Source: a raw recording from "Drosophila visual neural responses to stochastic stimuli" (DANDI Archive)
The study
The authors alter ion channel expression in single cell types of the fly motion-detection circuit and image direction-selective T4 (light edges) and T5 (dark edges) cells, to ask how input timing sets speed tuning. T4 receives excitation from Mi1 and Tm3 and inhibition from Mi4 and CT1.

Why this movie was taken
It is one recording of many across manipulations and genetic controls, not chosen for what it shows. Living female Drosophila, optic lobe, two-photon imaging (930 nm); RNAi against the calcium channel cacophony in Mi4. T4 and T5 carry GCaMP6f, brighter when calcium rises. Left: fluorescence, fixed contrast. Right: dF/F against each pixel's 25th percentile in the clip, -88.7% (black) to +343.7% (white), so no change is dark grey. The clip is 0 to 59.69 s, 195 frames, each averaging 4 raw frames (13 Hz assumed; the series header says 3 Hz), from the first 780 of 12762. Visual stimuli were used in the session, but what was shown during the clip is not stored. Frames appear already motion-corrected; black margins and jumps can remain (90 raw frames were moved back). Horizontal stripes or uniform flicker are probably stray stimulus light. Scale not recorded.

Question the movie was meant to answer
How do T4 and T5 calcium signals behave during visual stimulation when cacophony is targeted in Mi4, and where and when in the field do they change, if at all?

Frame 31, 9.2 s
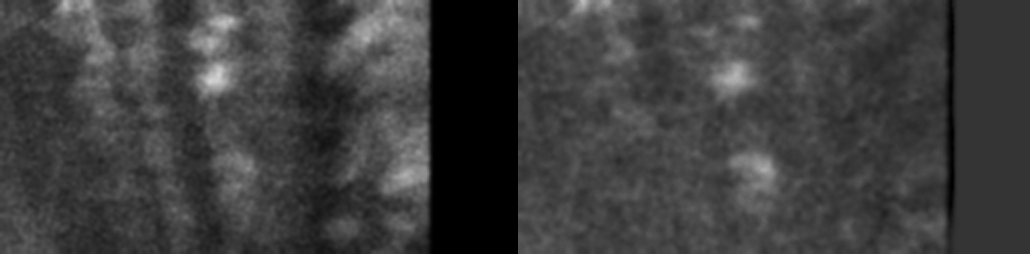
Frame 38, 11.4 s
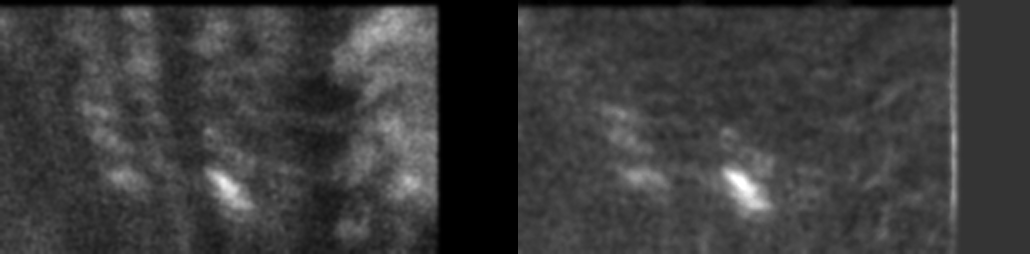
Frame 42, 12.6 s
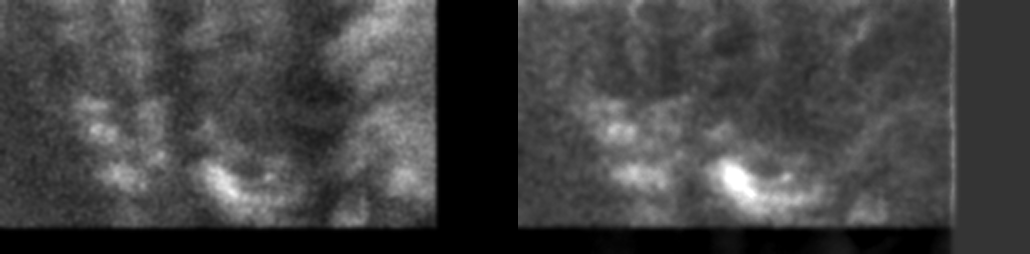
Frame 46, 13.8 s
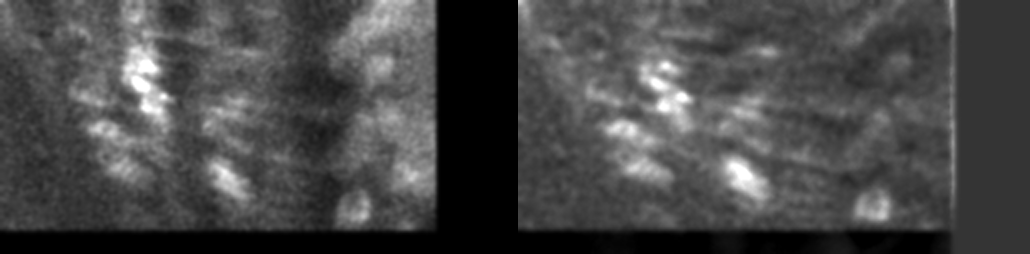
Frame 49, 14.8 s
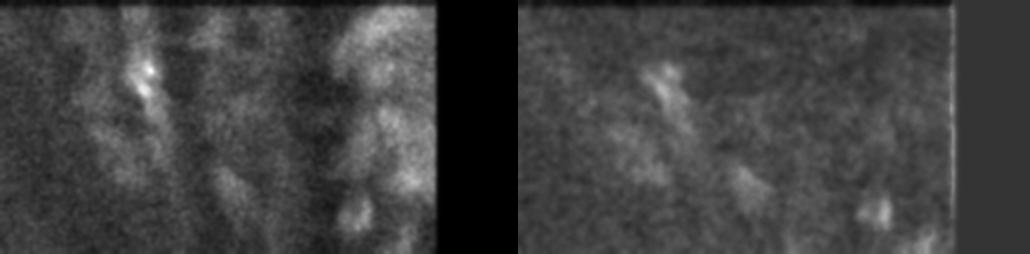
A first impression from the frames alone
The same spatial sequence plays twice, about 49 s apart, but the first run stalls and the second does not. Seen: the maps at 8.3 and 57.8 s are nearly the same (outer arc, compact inner clump, weak fourth band, quiet strip), and the deeper inner patch follows at 9.2 and again at 58.5 s. The runs then diverge. Signal nearly dies at 10.2-10.8 s before the oblique inner site and outer midportion light at 11.4 s. In the second run the patch strengthens without a pause, and by 59.7 s roughly the same far inner and outer positions are bright. The far inner site is a narrow oblique profile in the first run and broad in the second. Inference: the same retinotopic path may be driven at a different speed or with a different pause, or the same stimulus may meet a different adaptation state. Two near-repeats within one fly offer an internal comparison of timing, which is what the study is about.

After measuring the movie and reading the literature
Repeated sweep gives same map, different brightness
A wave of activity crosses this fly's motion-detecting layers twice, 49 seconds apart, probably because the same stimulus was shown twice; the second wave neither gains nor loses time by the end of the clip, and the patches differ mainly in brightness, as they also do in a control fly.

The stimulus log is not stored, so the decisive test, what was shown at 8 s and at 57 s, cannot be run. What follows rests on the pixels.

T4 and T5 terminals lie in retinotopic layers, so a moving edge should send calcium along one or more bands. The first reader saw such a sequence twice and thought that the first stalled while the second did not.

The repeat is there. Registered maps of run 1 find their best later match in run 2, with r of about 0.6 to 0.84, and similarity peaks at a lag of 48.9 s. Stray light leaves a timetable shared by six of six recordings, with brightening sweeps from about 8, 32 and 56 s. In four of six the third sweep overlays the first with under 4% residual; in this fly and the control the fit is poorer, because calcium contaminates the background. Three of five other flies have their highest map correlation at 48-49 s, one of them clearly. I infer a repeated edge stimulus, like the one with which another laboratory starts its T4/T5 recordings.

The stall is mostly not there. The deeper inner patch dips in frame 34, well beyond noise; a second low point at frame 36 does not survive subtraction of the adjacent gap. The outer band does not dip. The lag between runs begins at 48.8 s, rises to 50.1 s (49.2-50.1) midway and ends at 48.9 s. Midway, therefore, run 2 is later by about a second, opposite to the claim, and the two end level. A similar excursion occurs in the slo-RNAi control.

The narrow-versus-broad contrast comes from the excerpt. The clip ends at run-1 phase 10.8 s, before the oblique profile appears at frame 37, and run-1 frame 36 is also diffuse.

Amplitude does differ. Beyond noise, 25 of 53 sites change more than two-fold, 19 up and 6 down; in the control 19 of 55, in the second cac-RNAi fly 17 of 62, in the Tm3-slo fly only 3 of 31. With one control this gives no reason to invoke Mi4. Static tissue keeps its fine pattern between runs, which speaks against a large axial shift, though not a local one. Adaptation and gain cannot be separated with one pair.

Large trial-to-trial gain variation is published for fly visual projection neurons. The source paper could not be opened. This is an ordinary repeated stimulus with ordinary variation in response size.

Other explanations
1. Different stimulus speed or a pause in run 1. For: real 1 s mid-run lag excursion. Against: run 2 is the late one, lag returns to 48.9 s, similar excursion in the control, luminance waveform repeats. 0.05.
2. Opposite contrast polarity. Against: both runs fall on brightening; not directly tested by a log. 0.03.
3. Axial shift or registration. For: 90 raw frames moved back in this movie; frame 195 shifted 6 px. Against: fine pattern of the static tissue at right agrees between runs (r 0.959 and 0.971, typical far pairs 0.945, 95th percentile 0.969). That tissue lies outside the bands, so a local tilt is not excluded. Contribution 0.2.
4. Adaptation or onset state. For: most large changes are increases (19 of 25 in main, 18 of 19 in control). Against: inner top falls (2.05 to 1.27) and sites go both ways. Not separable with one pair; 0.25 as a contributing cause.
5. Mi4 knockdown. Against: control shows comparable variation (19 of 55 sites); one control fly only. 0.04.
6. Duplicated frames. Against: maps alike, not identical (r at most 0.84). Below 0.01.
The contributions of 3 and 4 overlap with the main explanation.

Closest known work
PMC13211874 (opened), nearest: T4/T5 recordings 'always started by showing ON and OFF edges moving into four directions' at 20 deg/s for ROI selection, averaged over repetitions. Same: edge sweeps at recording start, repeated, T4/T5 terminals. Differs: another laboratory, no comparison of single space-time runs.
PMC9651947 (opened): large trial-to-trial amplitude variation with a shared gain factor in fly visual projection neurons. Same: amplitude varies across identical stimuli. Differs: other cells; shared rather than site-by-site.
PMC5582866 (opened): T4/T5 layers by preferred direction and retinotopic columns. Same: accounts for bands and ordered travel. Differs: no trial comparison.
PMC8371135 (opened): response variability over repetitions measured by a quality index. Differs: no travelling sequence.
PMC5047565 (opened): diagonal motion activates regions overlapping those of two cardinal directions. Differs: gratings, no repeats.
Left as new: only this pair of single runs, which is an instance and not a new effect.

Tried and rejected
Lasting pace difference: rejected, but a transient about 1 s mid-run delay of run 2 remains. Opposite polarity: disfavoured by background brightening. Defocus as cause of the dip: fine structure of static tissue unchanged (102-108, median 104) and its pattern agrees between runs. Narrow versus broad: phases not matched. Mutant-specific: rejected on one control. Dips of more than 30% of sites are not special to this fly: run 1 11%, run 2 4%; control 16% and 24%; rec_15983043 48% and 44%, some of which is noise. A check crashed after the main movie; a check is the rerun with a lower site threshold. In a check the noise-blind two-fold fractions were 47, 37, 10 and 35%; requiring differences beyond noise changes rec_15983043 to 27% (17 of 62), main 47% (25 of 53), control 35% (19 of 55), Tm3-slo 10% (3 of 31). Excerpting: the clip cuts run 2 at 10.8 s phase and creates the false shape contrast; averaging 4 raw frames limits timing to 0.31 s; the data are a single plane, with no projection; per-clip F0 scales both runs alike and cannot create their difference.

